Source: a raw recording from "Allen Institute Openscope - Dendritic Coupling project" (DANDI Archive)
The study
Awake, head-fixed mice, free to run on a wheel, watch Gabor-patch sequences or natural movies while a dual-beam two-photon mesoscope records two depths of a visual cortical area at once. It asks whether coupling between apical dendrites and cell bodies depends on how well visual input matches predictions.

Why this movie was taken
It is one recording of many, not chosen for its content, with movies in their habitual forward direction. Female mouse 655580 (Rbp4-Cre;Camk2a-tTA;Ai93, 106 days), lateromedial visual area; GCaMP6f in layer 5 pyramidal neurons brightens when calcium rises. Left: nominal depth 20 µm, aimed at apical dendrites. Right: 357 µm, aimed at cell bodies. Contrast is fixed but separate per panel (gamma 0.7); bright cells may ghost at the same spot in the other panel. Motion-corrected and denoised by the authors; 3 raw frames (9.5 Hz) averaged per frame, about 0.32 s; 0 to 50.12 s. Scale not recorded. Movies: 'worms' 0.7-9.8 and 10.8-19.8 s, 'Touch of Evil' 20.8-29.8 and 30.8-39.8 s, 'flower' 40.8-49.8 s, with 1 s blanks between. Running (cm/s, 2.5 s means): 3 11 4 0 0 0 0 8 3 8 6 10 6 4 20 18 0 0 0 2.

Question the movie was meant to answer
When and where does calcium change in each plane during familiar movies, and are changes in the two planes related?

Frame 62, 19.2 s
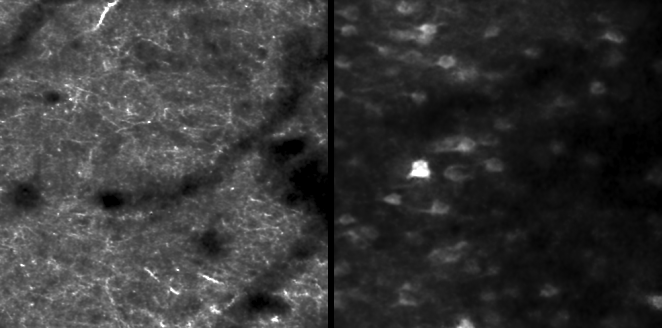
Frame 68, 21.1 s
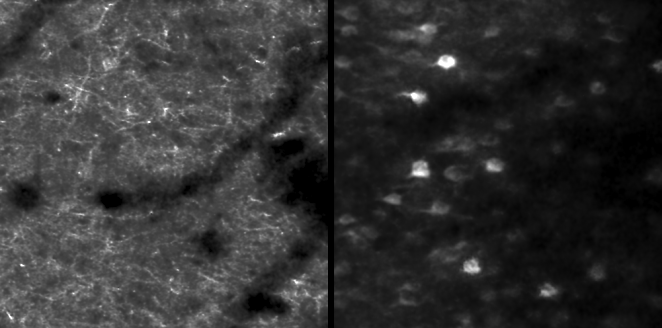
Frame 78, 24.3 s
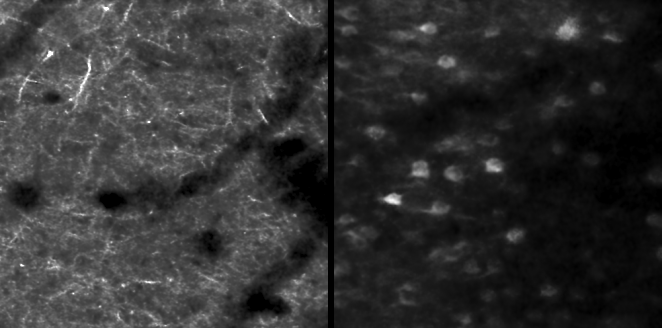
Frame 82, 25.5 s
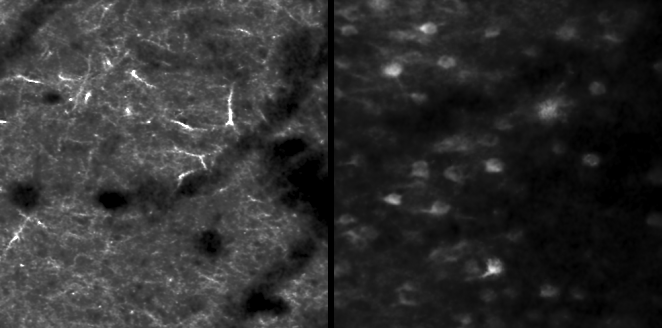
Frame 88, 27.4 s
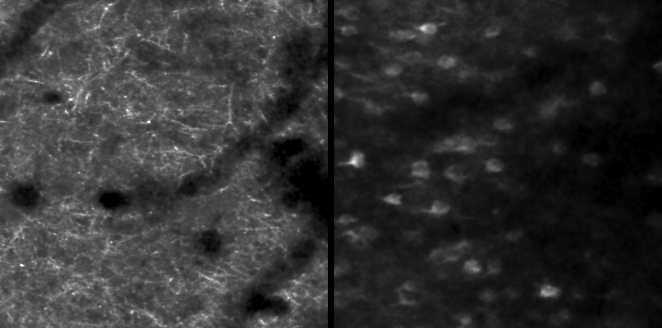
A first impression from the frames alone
Two neurons stay active across boundaries where the movie changes, but not where it repeats. Seen: the squarish soma is intensely bright by 19.2 s and still raised at 22.7-24.3 s. It is bright again at 39.1 s and still raised at 44.1 s. The ring-shaped soma saturates at 19.9 s and at 39.1-40.0 s and declines over several seconds each time. These episodes span worms to Touch of Evil and Touch of Evil to flower. At the two repeat boundaries the squarish cell is only moderate (9.8, 29.9 s) and dim soon after (11.3, 31.2 s), and the ring cell is dim or moderate. Inference: several seconds of raised signal implies continued firing rather than one burst. Activity that begins late in a second showing and outlasts the switch could carry a signal about the coming or actual change of movie, which bears on prediction. There are only two switches. Running also resumed before both, although it was present at the 29.8 s boundary too, and the squarish cell fires at other times (33.7 s).

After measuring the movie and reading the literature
Two bright neurons flare around movie changes
Two of 56 mouse visual-cortex neurons were brighter around the two points where the movie title changed than around the two where it repeated, but only one was still distinctive just after the change, that cell also brightens late in most showings, and many neighbours fire at the same moment whatever the title, so a signal about the change is not shown.

The tests this claim most needs cannot be run: more switches, randomised order, pupil and the displayed frames. With two switches and two repeats in one recording, what follows is description.

The first reader saw two layer 5 neurons glow across title changes and less across repeats. Averaged from 1 s before clip end to 3 s after onset, this holds for both: 0.46, 2.41, 0.95, 2.17 for the square cell and 0.05, 2.02, 1.21, 1.62 for the ring cell (repeat, switch, repeat, switch). Correcting for 56 ROIs, the square cell remains unusual (p 0.033 or 0.054 by measure), with a post hoc window.

'Staying active across' the change holds less well. After onset, the ring cell is as active at a repeat as at one switch and more than at the other; it saturates at 32.2 s inside a repeated clip. The square cell is distinct for the first 1.5 s after a switch, but over 1-4 s its values (0.49, 1.42, 1.33, 1.43) no longer separate. It also rises in the last second of 4 of 5 showings, including both repeats. Its extra event in the blank at each switch is real, and its cause is unknown.

No switch preference appears in the population in any of four movie recordings. The rises begin before the clip ends, and both switches follow a second showing, so expectation of a change cannot be separated from order, state or chance. I put the change signal at about 5%.

The field has a stronger regularity. Activity repeats every 10 s, without a 10-s peak in two Gabor recordings. Different titles correlate as well as the same title (0.231 and 0.213). Four of 56 ROIs peak at 6.9-7.2 s in every showing of three titles, with little change in local background. The square cell partly fits this pattern; the ring cell does not. Against a shared gain change, the four locked cells are no stronger before switches. The locking is weaker in two other recordings and at chance in mouse 641331. Shared image events, labels that do not match the display, or elapsed time could each explain it; mechanism is untested.

Processing: three-frame averaging and denoising blur onsets by about 0.3 s and could smooth decay, but cannot create multi-second, cell-specific differences or 10-s periodicity. Clipping makes peaks lower bounds. The 50-s excerpt is the serious limit, since it sets the number of boundaries and could give the contrast by chance.

The nearest opened paper, PMC8397750, already reports timed movie episodes with unstable gain in V1. What is left is locking across titles in LM layer 5.

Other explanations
1. Chance, with two cells picked from 56 and two switches: about 40% (overlaps with 2 and the best explanation). For: population p 0.16; 3 separating ROIs against 1.1 by chance. Against: square cell family-wise p 0.033.
2. Behavioural state (running, arousal): contributing, about 35%. For: still at the first repeat, running before both switches. Against: 10 cm/s before the second repeat with a modest response; binned r with running -0.15 (square) and 0.33 (ring); locked cells show no common gain change. Pupil not available.
3. Signal of a coming or actual change of movie: about 5%. For: both boundaries exceed both repeats in the main window, and the square cell is most distinct in the first 1.5 s after the switch. Against: rises start before the clip ends, with no stated cue to the next title; square also rises at repeats; ring fires fully inside a repeat; no population effect in 4 of 4 recordings.
4. Larger response late in a second showing: about 10%; fully confounded, as both switches follow a second showing.
5. Titles do not mark distinct displayed images, or clips share events at fixed times: about 30% in some form. For: peaks near 7.1 s in W, T and F in LM; 2 PM cells of the same mouse near 7.2 s in T and F. Against: the thin-dendrite cell fires late at 7.3 s in both T showings, about 8 s in F, and not late in W2.
6. Motion, crosstalk, saturation or denoising: <3% for the existence of the events.

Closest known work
Nearest: PMC8397750 (opened, passages). V1 layer 2/3 responses to repeated natural movies are sparse episodes, precise in time and unstable in gain. Same: episodic, clip-timed responses of variable size. Differs: one looped clip, V1 layer 2/3, gain compared across weeks. What is left as new: locking shared across nominally different titles, in LM layer 5, which may be a stimulus or label matter.
PMC10849505 (opened, passages): after training, more V1 layer 2/3 cells are active at onset or just before a transition, and some ramp in gray. Same: activity clustered before a transition. Differs: 250 ms gratings, no change of clip.
PMC13496207 (opened, passages): ramping in passive VIS/PPC reflects elapsed time rather than prediction. Same: time-locked activity that looks anticipatory. Differs: layer 2/3, intervals to 2.5 s.
PMC8967903 (opened, passages): running modulates cells diversely in LM and layer 5. Differs: no boundary analysis.
PMC10860604 (opened, passages): OpenScope soma and dendrite responses to pattern violations. Differs: no natural movies in passages found.
PMC11281783 (abstract only): cholinergic locomotion signal enhances layer 5 responses.

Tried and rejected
- Tests needed but not possible: all switches and repeats of the session, randomised order, pupil, fine running, stimulus frames.
- Population switch signal: none in 4 of 4 recordings.
- Ring cell as outlasting the switch: rejected, rank 52-54 of 56 in post-onset windows.
- Square cell as distinct beyond 1 s after onset: rejected (separation 0.09).
- Square cell rising in all five showings: narrowed to 4 of 5 (fifth step 0.26 z). In the same count 3 ROIs reach 4 of 5 and none 5 of 5 (rise >0.3 z; the printed label says >0.5).
- Shared gain increase before switches in four locked cells: not seen.
- Running: weak 2.5-s correlations.
- Motion: at most 0.3 px. Calcium decay alone: too short for the square cell.
- Plane-wide or neuropil flash as the cause of locking at 7.1 s: rejected, though the four cells correlate (r 0.55-0.92), so they are not four independent tests.
- Generality of title-independent locking: absent in mouse 641331 (different titles 0.012, p 0.14; same title 0.122).

